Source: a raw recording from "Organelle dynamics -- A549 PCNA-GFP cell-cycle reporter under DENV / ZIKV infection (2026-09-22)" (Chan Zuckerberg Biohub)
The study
Live A549 human lung adenocarcinoma cells, endogenously tagged with PCNA-GFP, were left uninfected or infected with Dengue or Zika virus (MOI 5), seeded at 70,000 cells per well and imaged in 3D on the mantis label-free and light-sheet microscope. This field is from the uninfected control well, C2. Left panel: PCNA-GFP fluorescence (white), which reports DNA replication foci in S phase. Right panel: label-free phase of the same field, one plane. There are 91 frames, 30 min apart, from 3 h to 48 h after the other wells were infected; 0.227 µm per pixel. The fluorescence is a projection that may not span the full cell depth, reduced in size and shown at gamma 0.55 with fixed contrast, so the brightest parts can saturate. Bleaching, drift and focus were not corrected. No channel reports infection, and the virtual stains are not shown.

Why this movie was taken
It is one of 28 control fields, filmed for comparison with 28 Dengue and 28 Zika fields, in a collection on organelle dynamics under infection. Fields of one well can overlap, so they are not independent replicates. It was not chosen for what it shows and may be uneventful.

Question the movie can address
How do PCNA signal, cell-cycle behaviour and cell appearance change, if at all, over about two days without virus?

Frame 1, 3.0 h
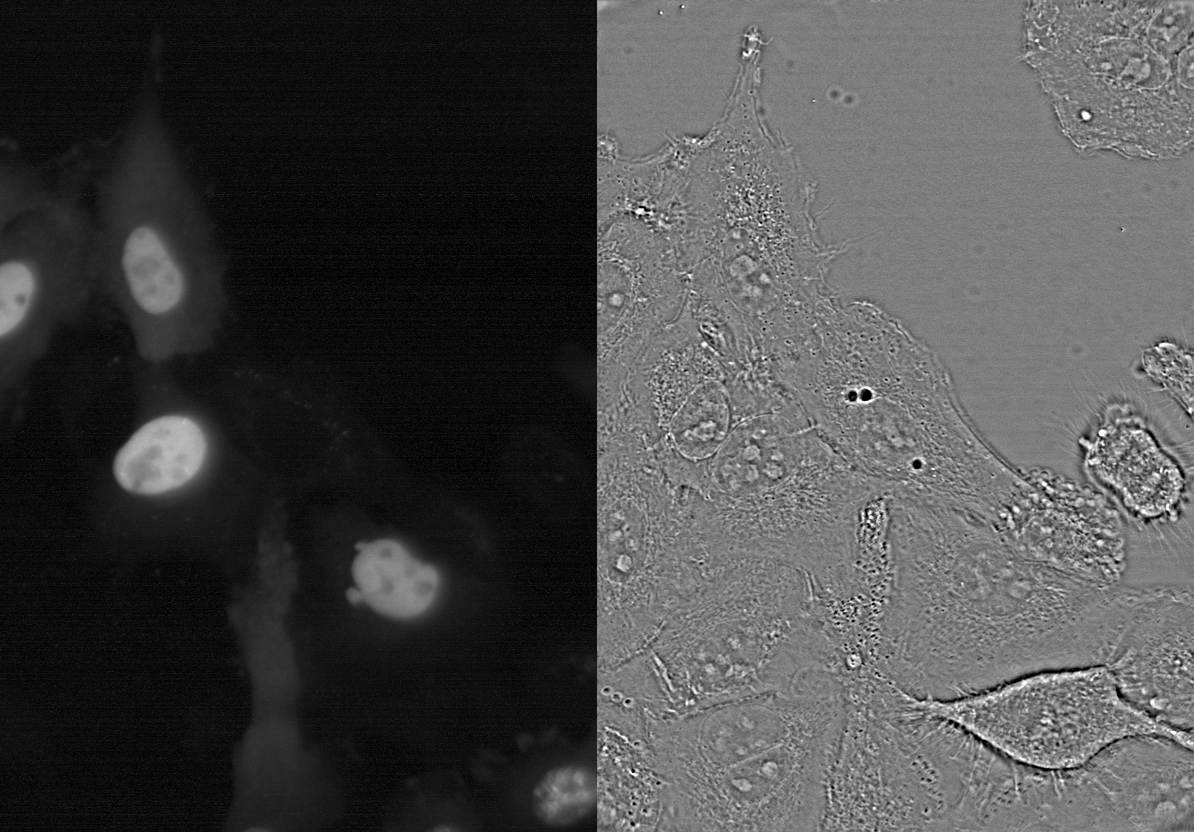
PCNA is the ring-shaped clamp that holds DNA polymerases on their template, so its distribution reports cell-cycle stage. In G1 and G2 it is spread through the nucleoplasm. In S phase it gathers at replication foci, fine and numerous early, at the nuclear and nucleolar rims in mid S, and in fewer, larger clusters late. At mitosis the nuclear envelope opens and PCNA disperses through the cell. Without virus, the experiment asks how these A549 cells cycle, move and age in culture over two days, the baseline for judging Dengue and Zika effects.

The cells form a spread epithelial sheet with a free edge, where some extend thin protrusions and a few compact cells are rounded up, by mitosis, poor attachment or death; one frame cannot say which. Only some nuclei carry strong PCNA-GFP, although phase shows many more with clear nucleoli, so tagging or expression is probably uneven. Most bright nuclei have smooth signal with dark nucleoli, fitting G1 or G2, though very fine early-S foci could be blurred by projection. The brightest of the upper group has a few tiny spots, too few to stage it. A nucleus at the lower edge is grainy, with PCNA in clumps around dark nucleoli, so it is probably replicating; one frame cannot say how far through S phase it is. Another is lobed with small buds, suggesting an earlier faulty division.

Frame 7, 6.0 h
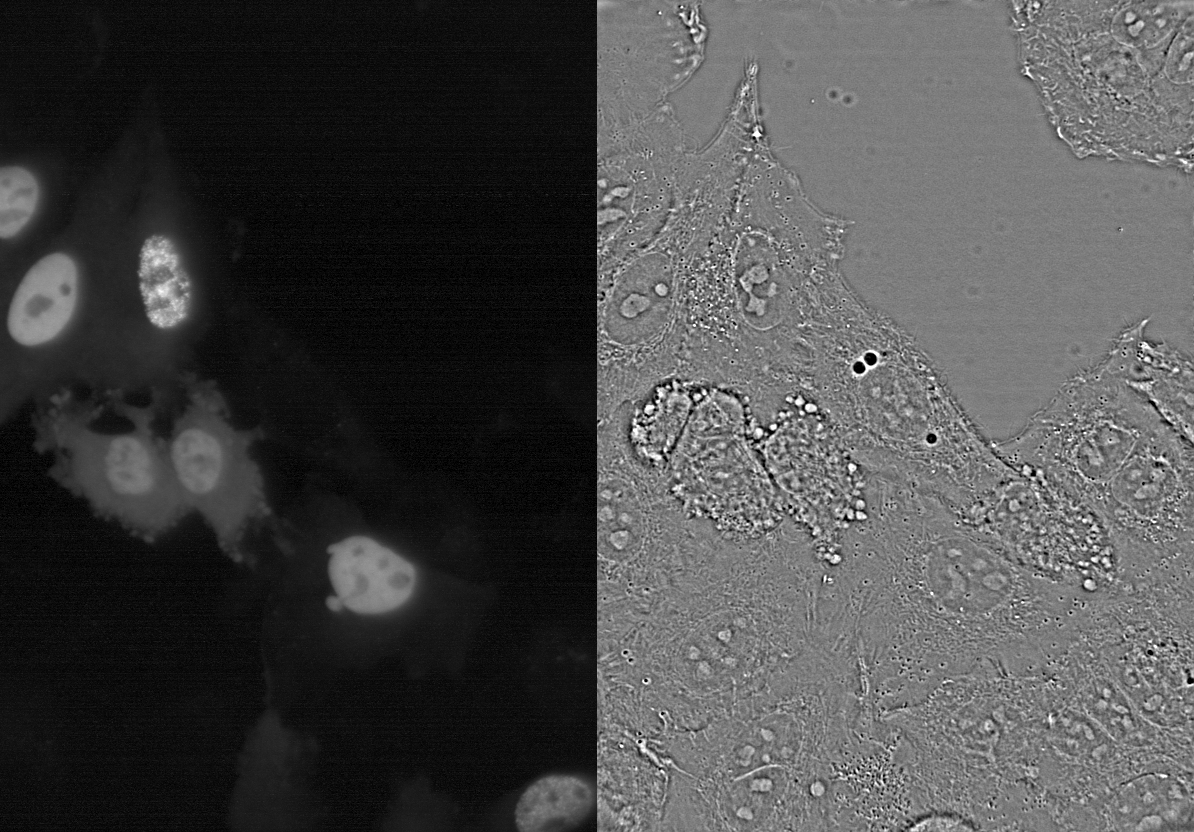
The uninfected cells are cycling actively. The brightest nucleus in the upper group was in G2: after 4.5 h its envelope opened, and by 5.0 h PCNA filled the whole retracted, still angular cell. Two daughters had separated by 5.5 h. By 6.0 h they are re-importing PCNA into new nuclei while respreading with ruffled, blebby edges, probably as the relaxing cortex rebuilds adhesions. The dim neighbour rounds up alongside and probably divides too, but carries too little PCNA-GFP to confirm this.

The nucleus above enters S phase abruptly. Its PCNA is smooth until 3.5 h, only slightly grainy at 4.0 h, and by 4.5 h it is packed into bright foci over a dimmer nucleoplasm, as a large soluble pool is loaded onto chromatin. The foci then persist. The lower-edge nucleus loses its large clumps, but finer grain remains rather than a smooth signal, so it is still replicating with its foci redistributed.

Phase now favours mitosis for some compact cells: those at the free edge flatten and rejoin the sheet, and the tapered cell becomes an apparent pair at 4.0 h before spreading. The lobed nucleus keeps its buds and smooth signal.

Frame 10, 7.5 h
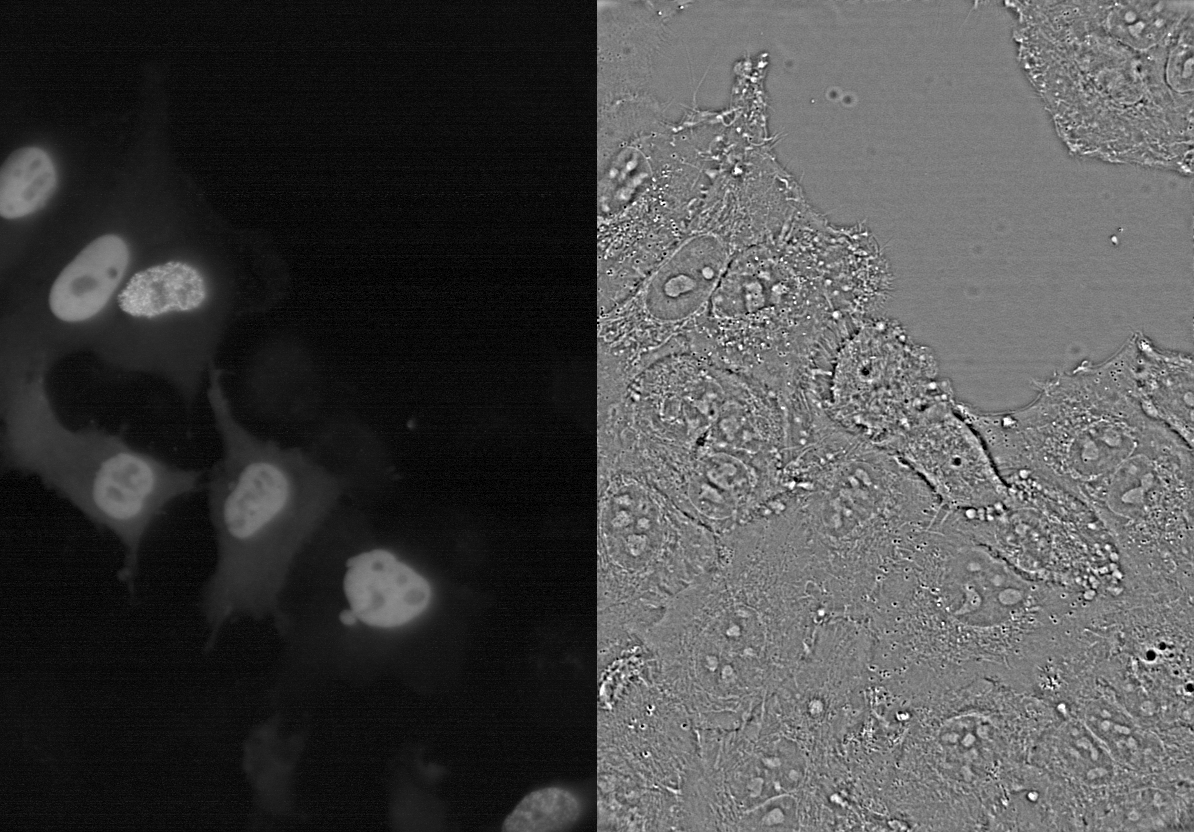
Two divisions are at different stages. The PCNA-bright daughters are settling into early G1: they lose their blebs, extend broad processes, some with ragged tips, and move apart while their nuclei enlarge and nucleoli stand out. PCNA is concentrated in those nuclei, but much remains in the cytoplasm, so import is probably incomplete. In phase, two nuclei side by side now fill the PCNA-poor gap between them, supporting division of the dim neighbour.

At the free edge, a flat cell rounds up by 7.0 h, held by retraction fibres that keep its adhesion sites, and becomes two cells by 7.5 h. Its faint PCNA-GFP barely reports this.

The S-phase nucleus swings around and moves beside its smooth neighbour. Its foci look finer and more evenly spread than at 4.5 to 6.0 h, perhaps because replication domains change, but the nucleus also reorients, which could separate overlapping foci in projection. It is still replicating. The neighbour stays smooth, so proximity does not synchronise them.

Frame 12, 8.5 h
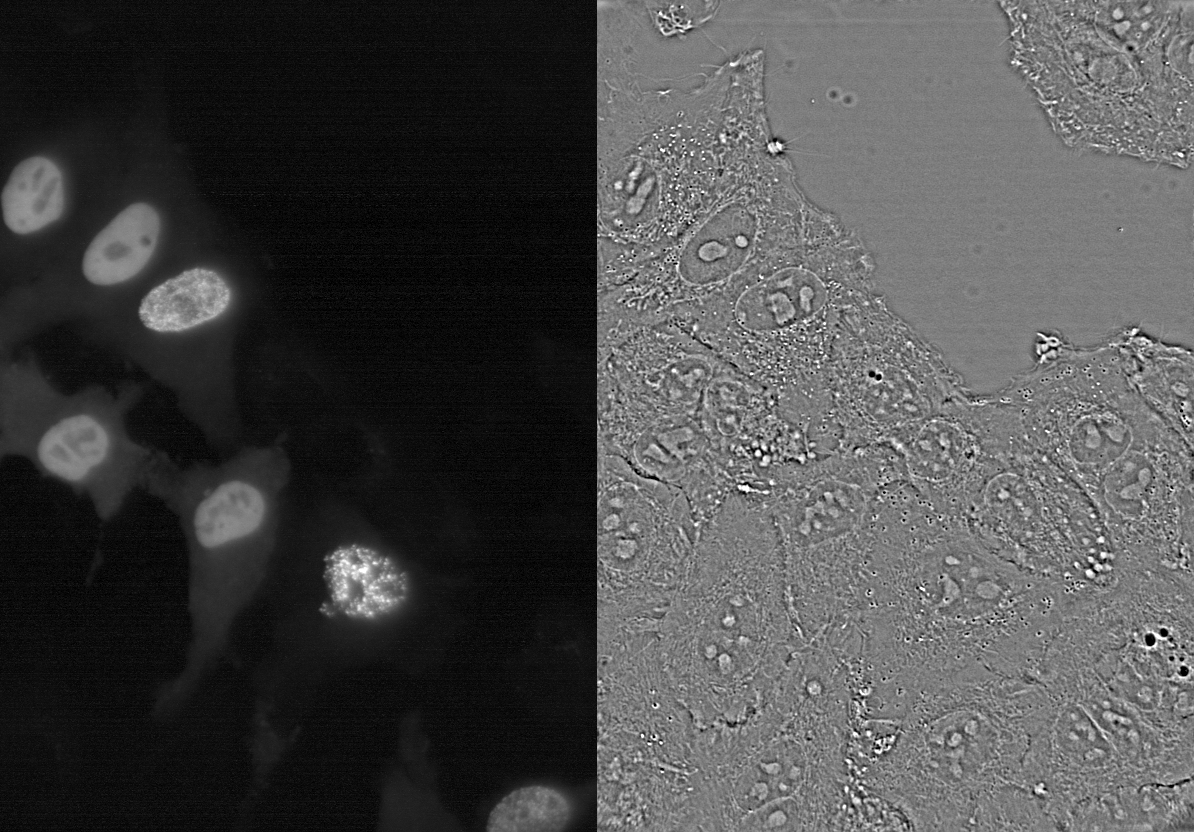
The lobed nucleus has most likely entered S phase. Its PCNA was smooth at 7.5 h and slightly grainy with a few spots at 8.0 h, and by 8.5 h it is packed into bright foci with a much dimmer nucleoplasm, as if a large soluble pool has been loaded onto chromatin. Its nucleoli persist in phase, which argues against mitosis. Spots also appear in the bud region, suggesting that DNA there replicates too. The smooth signal before this was therefore probably G1. In other cells the first foci are small (PMC5464964), but the older S-phase nucleus here also filled with coarse foci within about 30 min at 4.5 h, so this may be how S-phase entry looks in this line; damage-induced PCNA loading remains possible.

The older S-phase nucleus keeps fine, dense foci while regaining a smooth oval outline; its neighbour stays smooth.

The PCNA-bright daughters remain in G1, still smooth, with one stretching a long process. At the free edge, the new daughters flatten and rebuild nuclei with visible nucleoli, one lagging at 8.0 h, so the margin is again a continuous spread sheet. The lower-edge nucleus keeps fine, dense grain and is still replicating.

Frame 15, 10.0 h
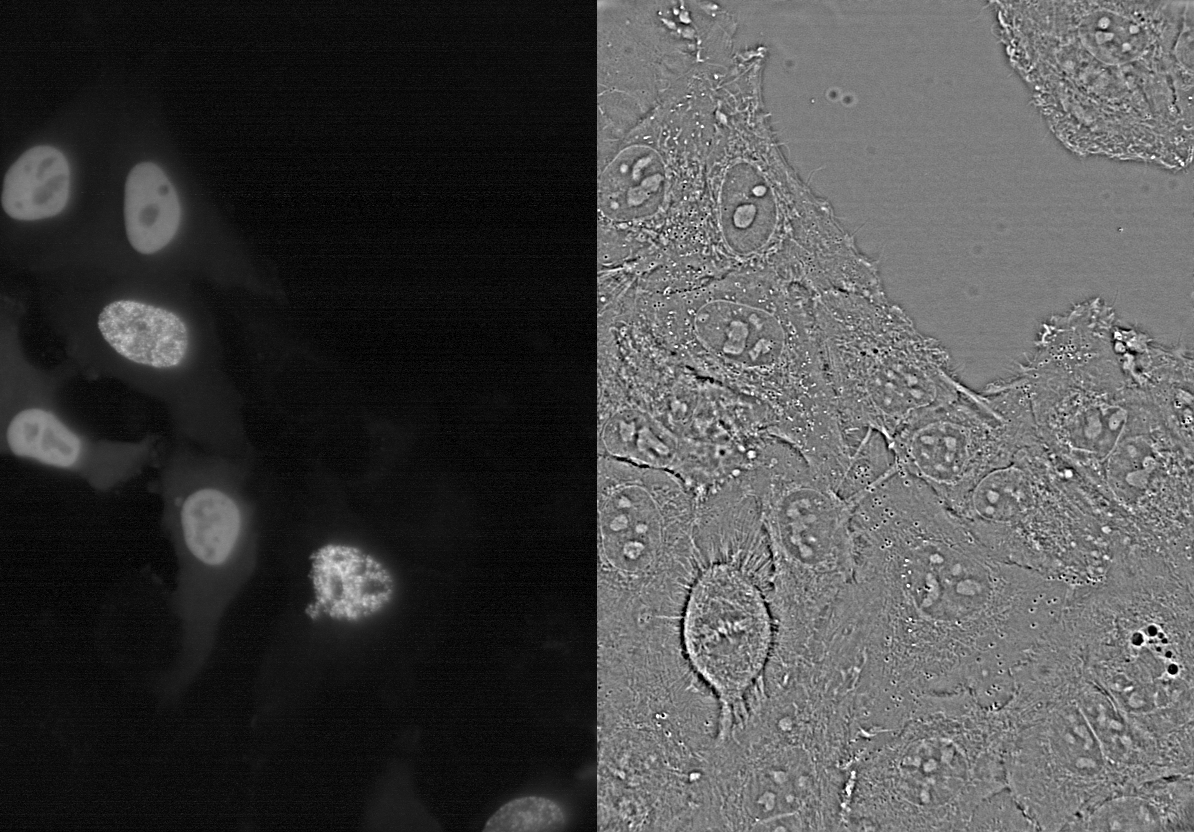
A PCNA-poor cell below the left-hand group enters mitosis. Its nucleoli are still distinct at 9.0 h and lost in grainy nuclear texture by 9.5 h, while it remains flat, consistent with prophase nucleolar disassembly. By 10.0 h it has rounded up within a fringe of retraction fibres, with an irregular chromosome band across its short axis, probably at or near metaphase. If the spindle stays perpendicular to this band, the daughters will separate along the long axis. PCNA-GFP barely reports any of this.

The lobed nucleus keeps its dense foci for the whole interval, now somewhat finer and more even. This persistence and rearrangement favour S phase over a brief damage response, without excluding damage. The older S-phase nucleus is still replicating about 6 h after its foci became visible, and moves away from its still-smooth neighbour.

The daughters of the earlier division remain in G1. Their cytoplasmic PCNA dims, probably through continued import and spreading. The lower-edge nucleus stays mottled.

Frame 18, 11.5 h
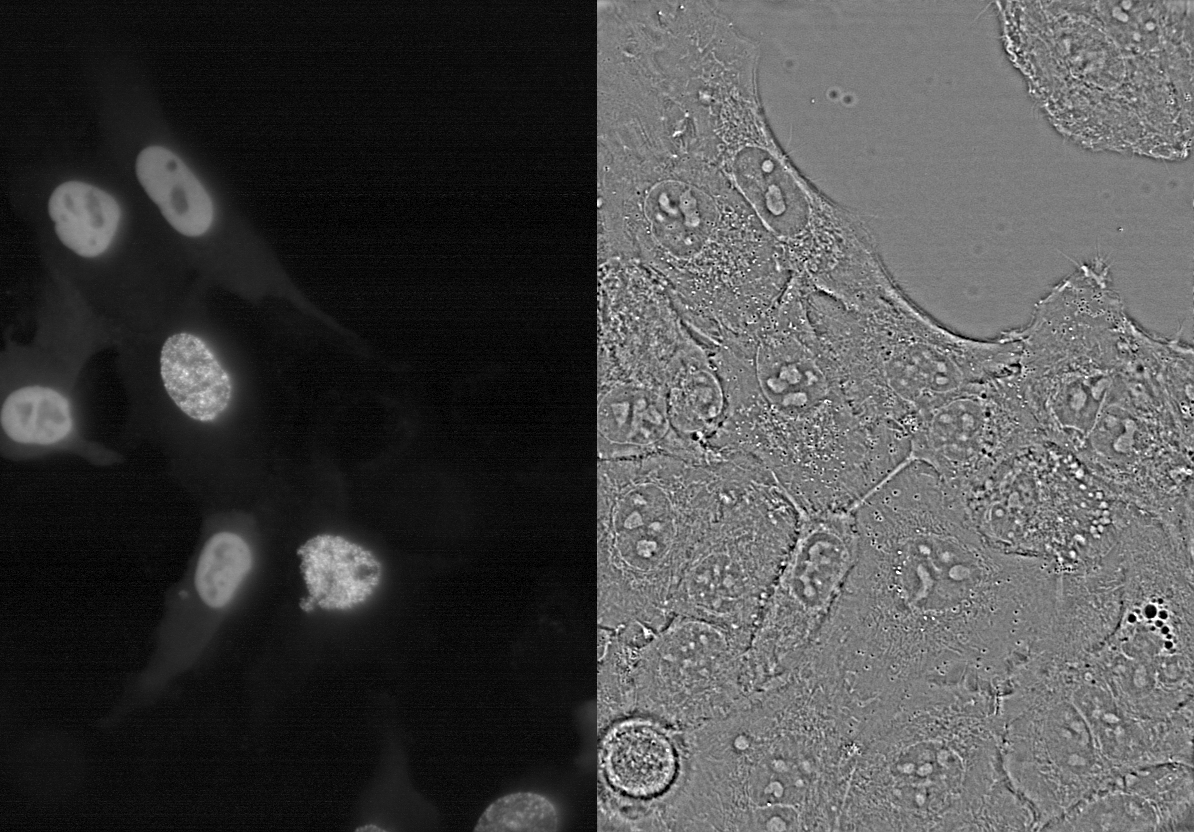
The PCNA-poor cell completes its division along the axis its metaphase band predicted. By 10.5 h two daughters lie end to end, the lower still compact and fringed, and by 11.5 h both are flat with nucleoli reforming, so the step from metaphase to separated daughters took 30 min or less. At the left margin, another cell is round by 11.0 h and remains so. Its dim PCNA haze would fit mitosis, but a detached or dying cell is possible.

The older S-phase nucleus is still replicating about 7.5 h after its foci became visible, with a few brighter clusters appearing by 11.5 h that could mark a shift toward later replication. The lobed nucleus also keeps its foci, further favouring S phase.

The G1 daughters stay smooth while one swaps its protrusions and the other elongates away. Beside the gap, a smooth PCNA-bright cell elongates along the free edge, which tightens from a ruffled margin into a concave arc, probably under actomyosin tension between anchored points.

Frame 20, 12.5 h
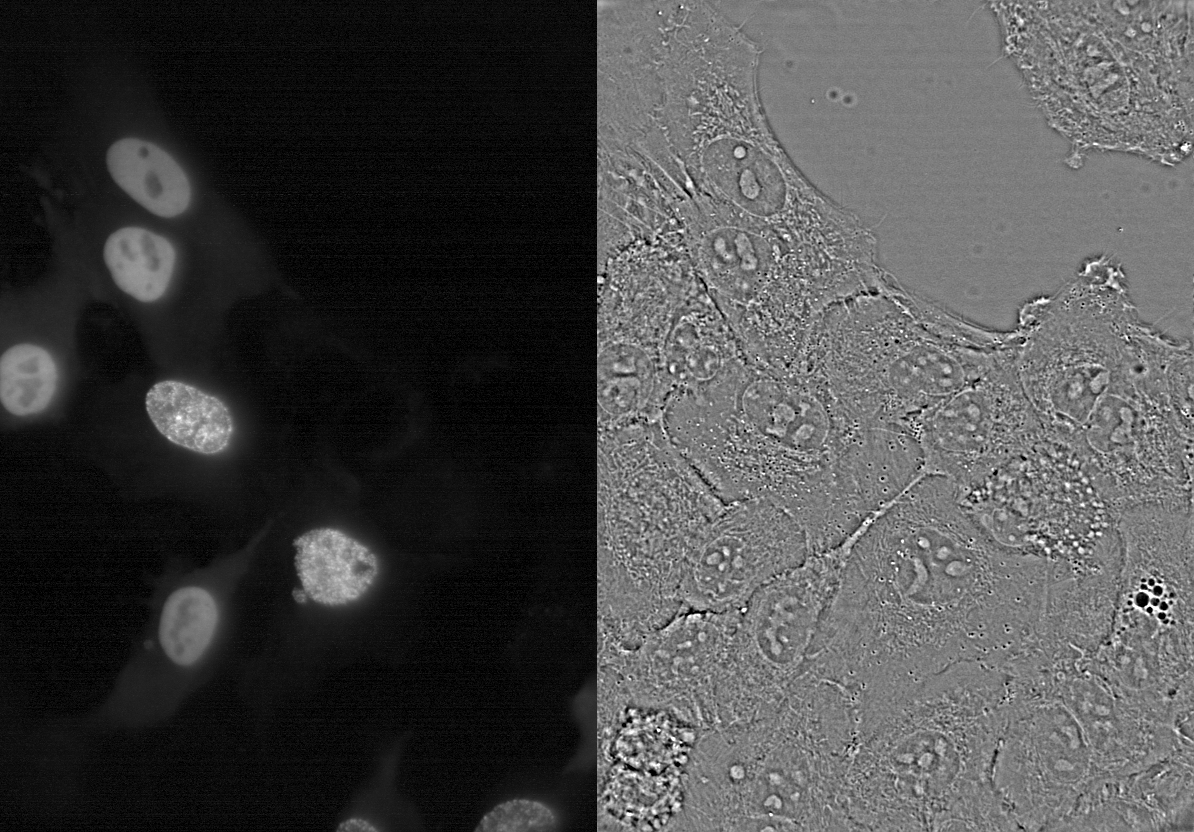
The older S-phase nucleus now shows a clearer mid-S pattern. By 12.5 h PCNA lines the nuclear rim and the borders of dark areas inside, probably nucleoli, with a few bright internal clusters. Replication has probably moved into peripheral and perinucleolar heterochromatin, supporting the shift suspected at 11.5 h. The lobed nucleus keeps fine, dense foci, and its bud now looks more separate, like a micronucleus, while still carrying PCNA.

The round cell at the left margin now looks mitotic: it is elongated and pinched by 12.0 h, and two compact, blebbing bodies lie end to end by 12.5 h. This favours cytokinesis, although apoptotic blebbing can look similar; respreading would settle it.

Beside the gap, the elongated smooth cell withdraws its long process and broadens. Another smooth nucleus moves in below it, notched at 12.0 h and rounded again by 12.5 h, suggesting transient deformation as its cell migrates. Neither shows replication foci.

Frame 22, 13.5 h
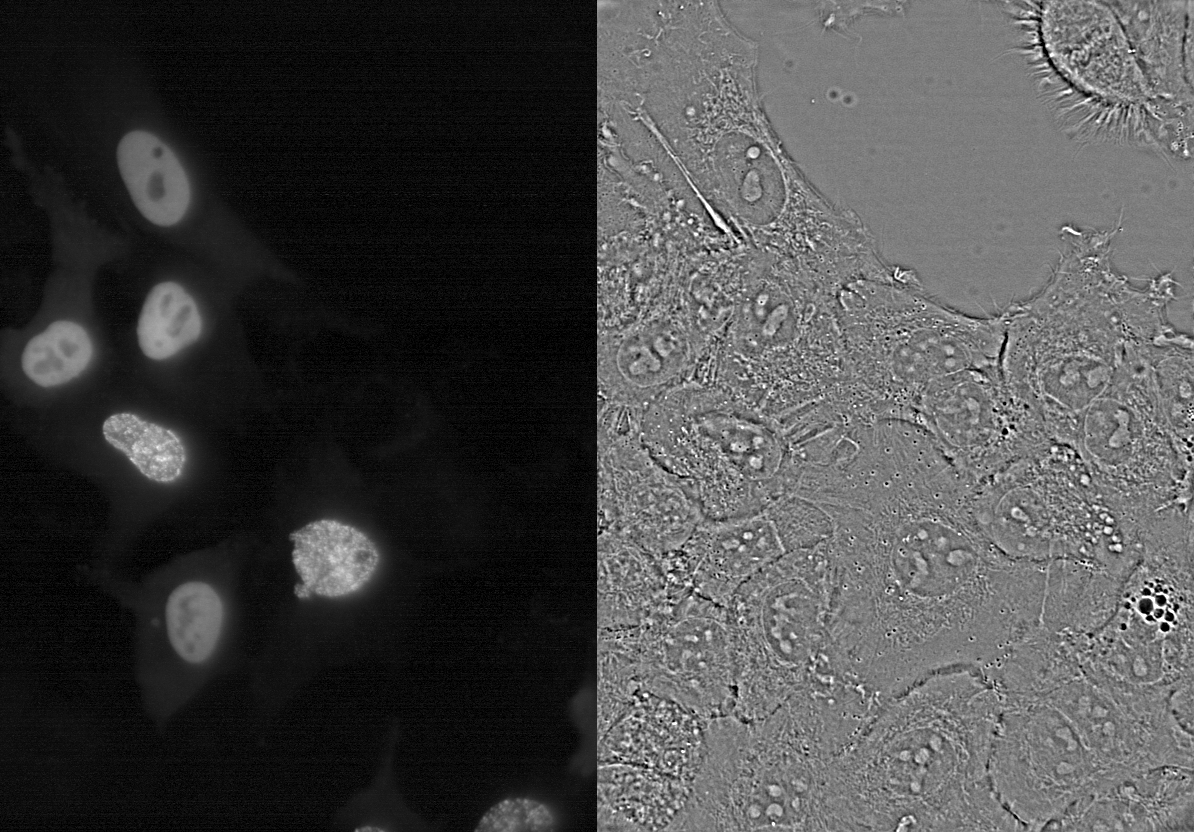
Another cell enters mitosis across the gap. Its nucleoli are distinct at 12.5 h and lost in grainy texture by 13.0 h while it is still flat, consistent with prophase, and by 13.5 h it has rounded up inside a dense fringe of retraction fibres. The blebbing pair at the lower left flattens and smooths, so cytokinesis is now much likelier than apoptosis. Just above, a broad flat cell at the margin rounds by 13.0 h and is spread again by 13.5 h; a fast division is likely, but daughters are not clearly resolved.

The older S-phase nucleus keeps its rim-lined mid-S pattern while narrowing into a pear shape. Its cell leaves retraction fibres behind as it shifts toward the left margin, so migration or crowding probably squeezes the nucleus without stopping replication. The lobed cell's sheet-like edge spreads toward the vacated area. Its nucleus is still replicating after about 5 h; its bud lies against it again, so the separation suggested at 12.5 h remains uncertain. The smooth nuclei stay smooth.

